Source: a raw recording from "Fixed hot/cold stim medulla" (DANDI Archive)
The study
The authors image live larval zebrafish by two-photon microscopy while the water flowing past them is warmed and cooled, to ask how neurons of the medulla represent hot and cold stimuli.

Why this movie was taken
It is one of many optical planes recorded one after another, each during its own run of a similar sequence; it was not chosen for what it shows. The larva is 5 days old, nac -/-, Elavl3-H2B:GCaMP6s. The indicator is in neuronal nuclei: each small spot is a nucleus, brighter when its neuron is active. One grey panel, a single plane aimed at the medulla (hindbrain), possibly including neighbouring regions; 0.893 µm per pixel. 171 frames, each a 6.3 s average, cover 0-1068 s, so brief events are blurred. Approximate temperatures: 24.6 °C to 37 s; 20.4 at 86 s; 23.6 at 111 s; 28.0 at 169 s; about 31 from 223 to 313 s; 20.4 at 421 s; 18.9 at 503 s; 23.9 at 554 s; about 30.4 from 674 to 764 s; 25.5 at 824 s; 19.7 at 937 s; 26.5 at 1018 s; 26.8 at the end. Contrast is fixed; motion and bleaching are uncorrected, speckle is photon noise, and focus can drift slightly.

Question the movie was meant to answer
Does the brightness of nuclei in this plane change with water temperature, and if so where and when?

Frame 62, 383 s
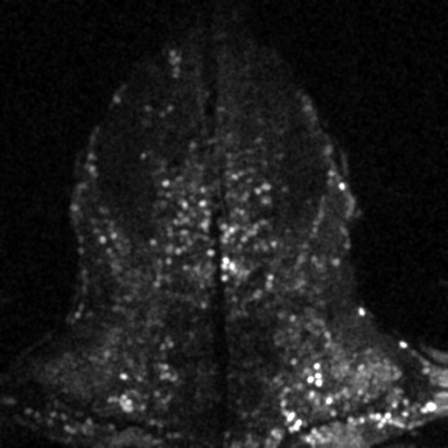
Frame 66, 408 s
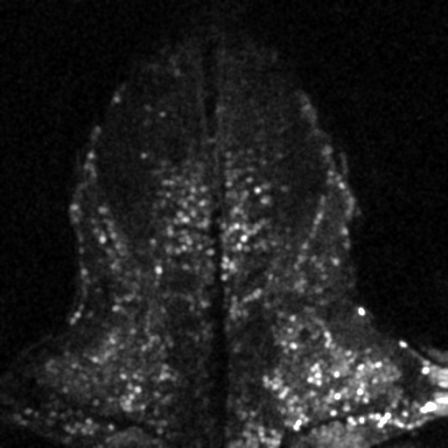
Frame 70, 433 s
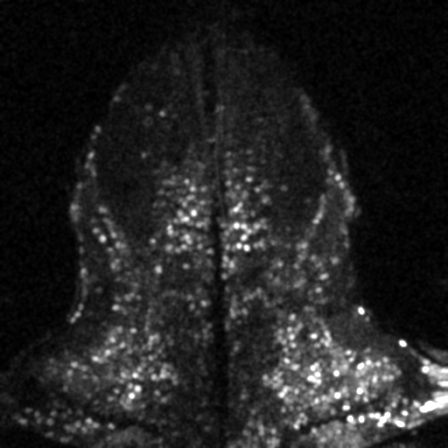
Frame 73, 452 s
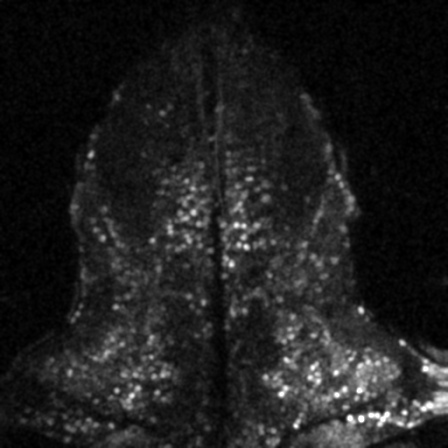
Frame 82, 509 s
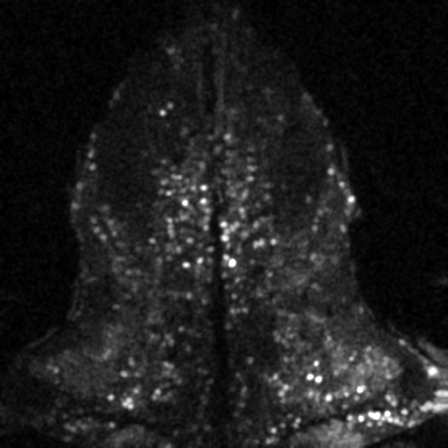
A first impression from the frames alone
Broad bilateral recruitment below about 22-23 °C, waning while the water stays cold. In all three coolings many flared-region neurons brighten together once the water passes about 22-23 °C (69-88, 402-440 and 898-942 s). The rise is widest and strongest in the second cooling. By 452-484 s it has fallen although the water is still near 20 °C and cooling slowly, and by 974 s it has eased again in maintained cold. The repeat and the two-sidedness point to a thresholded cold or cooling drive with adaptation. Arousal or cold-evoked motor drive could produce the same pattern. The region's identity is uncertain, and edge nuclei change during parts of the decline.

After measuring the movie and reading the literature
Cold water briefly recruits many front-hindbrain neurons
In three larval zebrafish, cooling the water to about 20–23 °C made many neurons on both sides of the hindbrain brighten together and then fade while the water stayed cold, whereas a similar cooling that stayed above 24 °C did not do the same; what drives this is untested.

First, what is missing: there is no tail record, calcium-insensitive marker, long cold hold or region label. The response is measured; its cause is not.

In the flared end of this plane, on both sides, many nuclei brighten when the water cools to the low twenties. Mean dF/F rises from about 0.65 to 1.9 at 415-446 s and returns to 0.82 by 470-500 s in still colder water. Of 154 nuclei, 96, 102 and 102 rise in the three coolings and 64 in all three; 77 of 102 second-cooling responders lose over half their rise [36]. Two parts of the first reading are too strong: the second cooling is not the widest, and in the third hold 73-82% of the rise remains [36].

The stimulus has an internal control. Cooling at 0.083 °C/s to 25.5 °C changes the mean by -0.06; cooling at 0.078 °C/s into the cold changes it by +1.00 [28, 36]. Cold-range cooling gives the larger response in 6 of 6 movies from three fish, with closely matched rates in three of them [28, 36]. Yet 25% of selected cells in main also rise in the warm range [28]. Models with temperature or rate alone predict held-out coolings poorly in 4 of 4 movies; combined models do better, but in main a simple sum nearly equals gating or adaptation [19]. Half-rise temperature varies from 20.3 to 23.5 °C between fish [17], so no fixed threshold is claimed.

Could processing have made it? The 6.3 s averaging and 1.3 px smoothing blur timing and mix neighbours, and hide swim bouts, but cannot create a rise tied to cold on three ramps. Fixed contrast clips bright pixels, which lowers peaks rather than inventing them. Single-plane imaging is the real concern: drift follows temperature, and a depth proxy explains much of the trace, though it includes active cells [18]. Similar warm frames stay dim, neuropil changes by 8%, and whole-region means and adjacent planes agree [18, 28, 33]. Drift could still distort the size of the fall.

An edge cluster has a similar time course [33]. It may be a sensory ganglion, but identity and drive are inferred. I first suggested that the flare is more phasic; with clipped pixels removed this holds in 1 of 4 movies, so it is withdrawn [36]. Cold-evoked arousal remains open.

In plane 17, one cooling of 18 across the six movies made nearly all nuclei rise tenfold for some 40 s [15, 35], with flat background [36]. It is a lead, close in kind to the calcium surge at 11 °C in PMC8996001 [31, 34], the nearest paper opened. What remains new is selective, repeated recruitment in mild cold. Transient cold responses are a known kind, and the source study probably examines these cells, so interest is moderate.

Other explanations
1. Focus drift (under 10% for the rise, about 15% for part of the fall). For: shift follows temperature; depth-proxy components explain 0.50-0.82 of the trace, more than a cold term (0.35-0.50), though the proxy contains active cells; late frames resemble peak frames less (0.76) than peak frames resemble each other (0.84); no warm frame reached full peak similarity [18]. Against: closest warm frames (0.76-0.79) have dF/F 0.55-0.89 versus 1.92; whole-region means rise on both sides, in adjacent planes and other fish [28].
2. Temperature effect on GCaMP or optics (under 5%). Neuropil changes 8%; signal falls as water cools further [33]. No insensitive marker.
3. Cold-evoked arousal or swimming (about 20%). Not testable here; jitter correlates -0.16 to -0.26 with brightness, a weak test at 6.3 s [28].
4. Mild cold-induced calcium surge (about 10%). For: plane 17 event [15, 35]; fish 92 reaches 87% of nuclei above dF/F 1 at its coldest [35]. Against: main peaks at 47% and repeats.

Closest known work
Nearest opened: PMC8996001 (Leyden 2022; passages). Gradual cooling to 11 °C induces a calcium surge in larval zebrafish hindbrain and pretectum, earlier in hindbrain. Same: cooling raises hindbrain calcium. Left as new: selective, repeated recruitment at about 20-23 °C, the contrast with warm-range cooling, and waning in held cold; none was seen in the passages read.
PMC12151342 (2025; opened in passages): thermal/motor behaviour at 25-28 °C and modelled mixed-selectivity neurons; no cold-range hindbrain recruitment in the passages read.
PMC10624821 (abstract only): Drosophila transient central thermosensory responses, independent of absolute temperature, unlike here.
Established knowledge: cold receptors commonly have a dynamic plus a smaller static response.

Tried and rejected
Temperature-only and rate-only models: worse on held-out coolings in 4 of 4 movies [19]. Fixed 22-23 °C threshold: fails between fish [17]. Thermal indicator effect: neuropil control [33]. Flare more phasic than edge cluster: 1 of 4 movies after excluding clipped pixels, withdrawn [36]. Clean depth match: only partial [18]. Jitter as motion proxy: no support, weak [28]. Could not run: bout regression (no tail record in these movies), insensitive marker, long holds, new ramp rates.

